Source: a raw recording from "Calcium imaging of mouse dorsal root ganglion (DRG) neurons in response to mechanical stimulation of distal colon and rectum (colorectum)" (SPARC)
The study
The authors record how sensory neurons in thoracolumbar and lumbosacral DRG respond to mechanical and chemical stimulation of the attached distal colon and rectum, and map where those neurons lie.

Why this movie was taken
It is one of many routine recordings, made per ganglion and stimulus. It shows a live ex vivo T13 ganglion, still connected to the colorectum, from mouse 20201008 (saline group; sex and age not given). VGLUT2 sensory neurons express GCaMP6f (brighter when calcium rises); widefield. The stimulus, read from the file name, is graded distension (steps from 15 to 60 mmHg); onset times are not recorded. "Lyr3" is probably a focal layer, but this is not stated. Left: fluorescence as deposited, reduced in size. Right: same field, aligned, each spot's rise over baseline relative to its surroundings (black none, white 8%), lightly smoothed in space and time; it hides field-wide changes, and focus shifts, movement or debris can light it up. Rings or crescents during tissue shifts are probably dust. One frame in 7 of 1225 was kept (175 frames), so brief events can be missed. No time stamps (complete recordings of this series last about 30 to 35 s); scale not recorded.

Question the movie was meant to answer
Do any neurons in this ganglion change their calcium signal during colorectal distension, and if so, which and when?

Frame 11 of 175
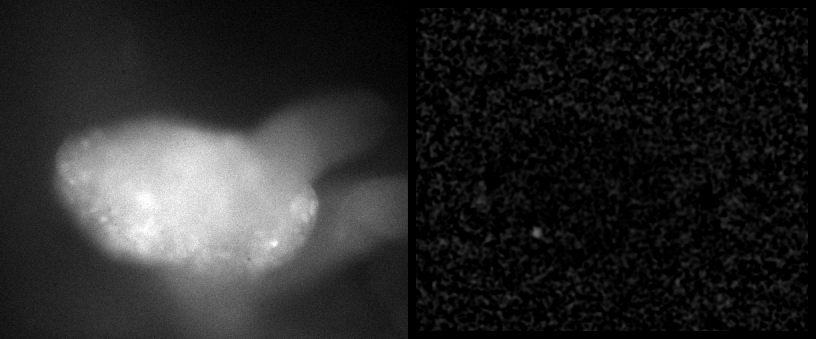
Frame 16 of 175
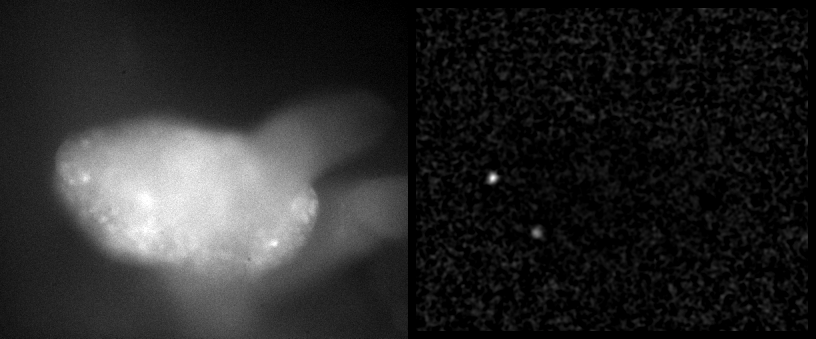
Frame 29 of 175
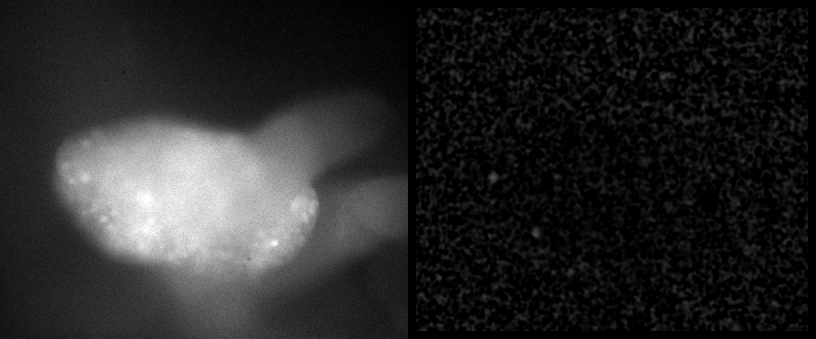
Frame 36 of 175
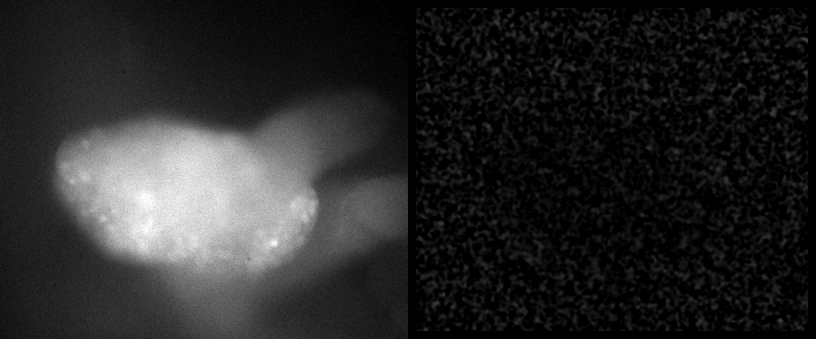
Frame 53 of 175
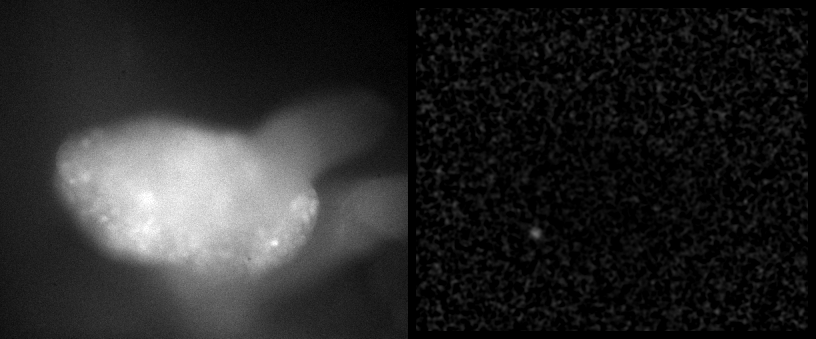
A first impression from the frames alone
One soma rises after all four apparent pressure steps, but response size is not in order. Seen: this soma brightens after each tissue shift (near frames 7, 40, 73 and 106), while neighbouring somata stay flat. The notes give about 15%, 7-9%, 15% and 25% above its opening level. Established: colorectal afferents can code distension in a graded way, and stretch responses can adapt. Inference: this is the best distension responder in the field. The weak second response could reflect fatigue after a first discharge, residual wall relaxation, or variable coupling of pressure to the ending. Pressure itself was not recorded.

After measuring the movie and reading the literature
Gut-stretch neuron answers unevenly, only strongest step reliable
One sensory nerve cell in a mouse ganglion lit up at each of four stretches of the attached bowel, weakest at the second, but in two other recordings of the same ganglion that pattern of sizes did not return, and only the fourth stretch was the strongest each time.

What cannot be tested comes first: there is no pressure log, the step order is not recorded in the file, and the order of the three recordings is unknown. The cause of the uneven responses is therefore inference.

What is seen is solid. One small soma at the end of the ganglion away from the nerve bundles brightens at 4 of 4 evenly spaced displacement blocks. Over the pre-step level it rises 15.4, 3.2, 15.5 and 22.3%. With levels before and after each step as reference the values are 11.9, 3.8, 13.5 and 15.6%. The second is the weakest either way. The lit area is one fixed cell, neighbours are nearly flat, and unaligned data agree. These are the only fast rises in its trace. Displacement peaks in the third block and brightness in the fourth. The panel used is fluorescence as deposited, and plateaus lasting some 20 kept frames cannot come from keeping one frame in seven.

The Methods describe 5-s steps of 15, 30, 45 and 60 mmHg and a class of afferents answering all four. In this recording the soma would fit that low-threshold muscular class, if the order is ascending.

Does the odd order repeat? In 0 of 2 further recordings. In Lyr2 the same soma, found at the place predicted from its neighbours to within about 1 px, gives +4.3, -0.5, -7.1 and +25.6%, with two rises that do not start at steps. In Lyr1, defocused, it gives 0.9, 0.8, 1.9 and 2.2%, all above a null sd of 0.2. The fourth response is the largest in 3 of 3 recordings, narrowly in Lyr1. A fixed uneven tuning is thus unlikely; variability on top of a graded response is the simplest account, from one soma and three runs.

Fatigue remains a serious rival. The first response declines within the inferred step, and a second soma in Lyr1 also shows a large first and small second response. But in Lyr2 soma A missed two steps after a weak first response. An unprompted late bump in the main movie, 3.2% against 4.9% for step two, shows that ongoing firing can add to or mask a step. The 2021 recipe I read lists no nifedipine, so muscle contraction is a possible, untested driver.

Graded responses, adaptation and baseline discharge of colonic afferents are known. The nearest paper, PMC7991386, uses this same test; I found nothing there on size order or run-to-run change. What remains is a modest caution: for this cell, one ascending series would not have given a stable class. Repeated, randomised steps with a pressure log would decide.

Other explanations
1. Fatigue or wall relaxation after the first step, the reader's suggestion, as the main cause in Lyr3: about 25%. For: first response declines within the step; gap only 9 frames (~2 s if steps last 5 s); soma q, in Lyr1 (179,176), gives +16.2, -1.2, +1.6, +8.9%, and at (179,175) in Lyr2, probably the same cell, +5.5, +1.5, +1.1, +1.7%. Against: A in Lyr2 does not answer steps 2 and 3 after only a weak first response; A is back in full at step 3 in Lyr3; in Lyr1 steps 1 and 2 are equal. q's step 2 value in Lyr1 is also lowered by incomplete recovery.
2. The second rise is a coincident unprompted burst: about 8%. For: the late bump is two thirds as large (3.2 against 4.9%) and Lyr2 shows rises not starting at steps. Against: it starts ~4 frames after onset and ends at the offset.
3. Motion, focus or alignment artefact: 2% or less. Neighbours flat, unaligned data agree, one fixed footprint, brightness does not follow displacement.
4. A non-ascending pressure order: about 5%. It would not explain why the profile differs between recordings with the same step timing.

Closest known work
Nearest: PMC7991386 (opened). Same preparation, stimulus and indicator, and a class of cells answering all four steps. What is left: the sizes out of order in one run and the changed profile of one soma between recordings, which I did not find in its text.
PMC6513768 (opened, keyword passages): same group, lumbosacral DRG, graded distension; Krebs lists nifedipine and indomethacin.
PMC6288476 (opened, passages; review): wide dynamic range muscular afferents; splanchnic ones adapt faster than pelvic ones to maintained distension. Maintained, not repeated, steps.
PMC4983623 (opened, passages): baseline splanchnic discharge in mouse colon, and ramps 1000 s apart to test reproducibility; here gaps are about 2 s.
PMC3791392 (opened, passages): maintained stretch gives ongoing calcium transients in mouse colon spinal afferent endings.
PMC7712199 (opened, passages): models of stretch encoding; no step-order result found.

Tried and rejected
Motion, focus and neuropil. A different neighbour for the weak second rise: rejected by footprint. Lyr2 and Lyr3 as one simultaneous two-camera run: slow displacement correlates (r 0.86-0.88), but jitter only 0.17-0.34 and soma A's traces differ, so probably separate runs; not proven. My first statement that the late bump equals the second response was too strong: 3.2 against 4.9%. Other active somata in this field (B, C, D) do not follow all four steps. S1, L2 and 20200320 T13 movies: top-varying pixels plotted; S1 looks motion-dominated, none tests A.
Could processing produce the finding? Measurements used the deposited-fluorescence panel, not the difference panel; the panel is 8-bit, reduced in size and keeps 1 frame in 7. Subsampling cannot create plateaus lasting some 20 kept frames but hides single bursts. Percentages depend on unknown background and out-of-focus light, so sizes must not be compared between focal layers, only order within each. Normalising to pre-step level lowers responses that follow incomplete recovery; the bracketed measure keeps step 2 weakest.

